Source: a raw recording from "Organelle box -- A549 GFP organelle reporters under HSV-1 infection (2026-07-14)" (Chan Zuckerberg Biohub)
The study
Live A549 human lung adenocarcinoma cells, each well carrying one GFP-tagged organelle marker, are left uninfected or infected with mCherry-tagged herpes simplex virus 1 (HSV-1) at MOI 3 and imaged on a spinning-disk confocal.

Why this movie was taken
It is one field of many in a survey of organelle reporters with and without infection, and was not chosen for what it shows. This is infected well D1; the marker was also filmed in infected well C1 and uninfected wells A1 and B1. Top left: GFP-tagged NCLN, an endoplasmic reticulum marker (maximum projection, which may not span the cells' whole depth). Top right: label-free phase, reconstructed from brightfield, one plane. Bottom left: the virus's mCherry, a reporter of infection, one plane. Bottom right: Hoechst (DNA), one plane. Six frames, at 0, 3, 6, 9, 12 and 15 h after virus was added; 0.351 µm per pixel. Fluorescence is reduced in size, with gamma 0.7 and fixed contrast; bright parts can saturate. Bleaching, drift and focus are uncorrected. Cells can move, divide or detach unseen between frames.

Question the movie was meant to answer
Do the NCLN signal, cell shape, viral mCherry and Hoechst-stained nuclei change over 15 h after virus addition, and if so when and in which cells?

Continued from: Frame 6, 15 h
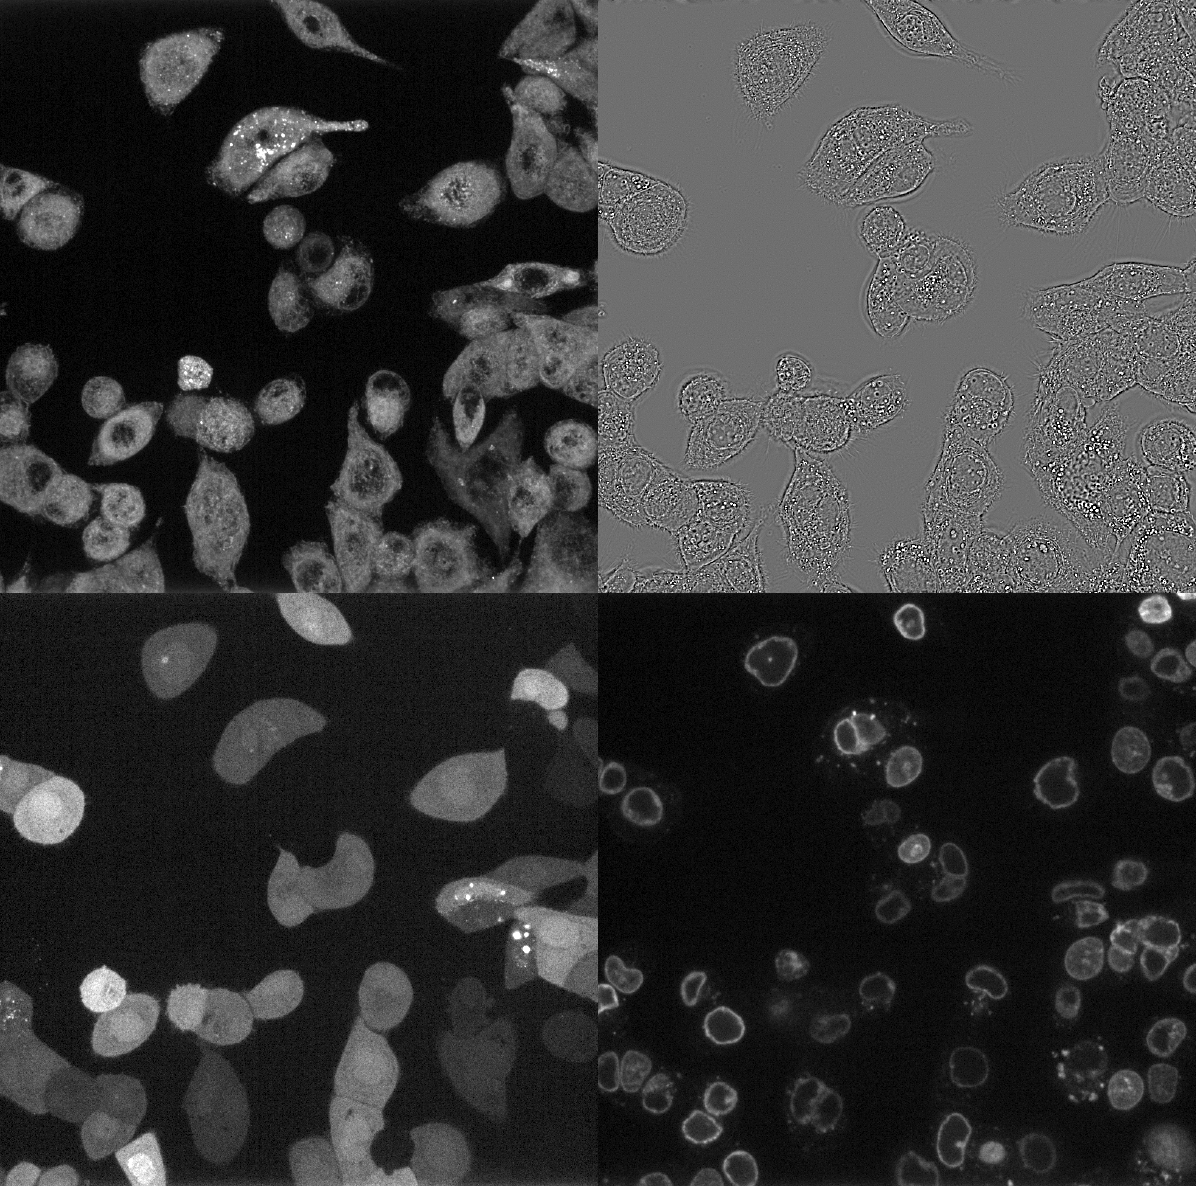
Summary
HSV-1 takes over A549 cells one by one, converting the nucleus into a site of viral replication while the host's ER network persists. At 0 h the cells form a spread sheet with textured nuclei and no established mCherry expression, though some edge cells already bleb. By 3 h many have retracted or rounded, and mCherry is clear in one cell and faint in a few others. Retraction continues as more cells become positive at 6 h. Expression spreads through much of the sheet by 9 h and most of it by 12 h. Staggered onset probably reflects different viral doses or entry times, with possible secondary infection.

In many positives, Hoechst becomes a rim around a dim interior, consistent with replication compartments displacing host chromatin, as known from other work (PMC6832731). By 15 h most positives are brighter and still attached, without widespread lysis, and some neighbours may have fused. One cell collapses by 6 h and never shows mCherry, so its death need not have followed visible viral expression.

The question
The movie and its companion wells answer much of it. mCherry rises from about 2% of the cell area at 3 h to 10% at 6 h, 45% at 9 h and nearly 80% at 15 h. Rim-weighted nuclei increase from about a fifth at 3 h to about 60% at 12–15 h, including the teardrop, oval and lower-left spindle cells; they stay rare in uninfected wells. Cells retract from 59% of the field at 0 h to 39% at 6 h and 35% at 15 h. Two other infected fields also shrink, whereas three uninfected fields spread, so retraction goes with infection even though it begins in cells without detectable mCherry. Blebbing does not, since it predates infection and occurs in uninfected cells. NCLN remains cytoplasmic, with local or temporary rearrangements. Its brightness within cells falls by 36–39% over 15 h in three infected fields, against 14–27% in three uninfected ones. Bleaching explains part; the rest could be reduced host synthesis, since HSV-1 degrades host mRNAs (PMC7925104), or shape change that the projection misrepresents. Volume measurements per cell are needed to decide.

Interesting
1. Infected central-cluster cells may fuse. Two cells are replaced by one outline with two nuclei at 12 h, and by 15 h the sharp mCherry step with a third cell is gone. Both sides brightened, so new expression could explain the levelling. Confidence is low to moderate for the first event and low for the second. Faster 3D imaging with a membrane marker, photobleaching one partner, or blocking viral fusion glycoproteins would test this.

2. The spindle cell beside the large punctate cell stays mCherry-negative from 9 to 15 h and keeps textured chromatin, despite touching an infected neighbour. It may have escaped entry or silenced the virus. The missing signal is fairly clear; the reason is unknown. Staining for ICP4 and viral DNA would separate these possibilities.

3. Bright mCherry puncta arise in two settings. The teardrop cell gains one within its nuclear outline at 12 h, while weakly labelled right-hand cells have faint puncta at 9 h that enlarge by 12 h. They could be reporter aggregates, viral assemblies or, in the right-hand cells, lysosomal material. Their presence is clear, their identity is not. Lysosome and capsid markers, with electron microscopy of the same cells, would identify them.

4. Cells that enter mitosis may divide incompletely. A DNA strand joins two daughters at 6 h, and another dividing pair lies in one outline with two rimmed nuclei from 12 h. Confidence is moderate to low with 3 h steps. Faster imaging with a membrane marker would show whether cytokinesis fails.

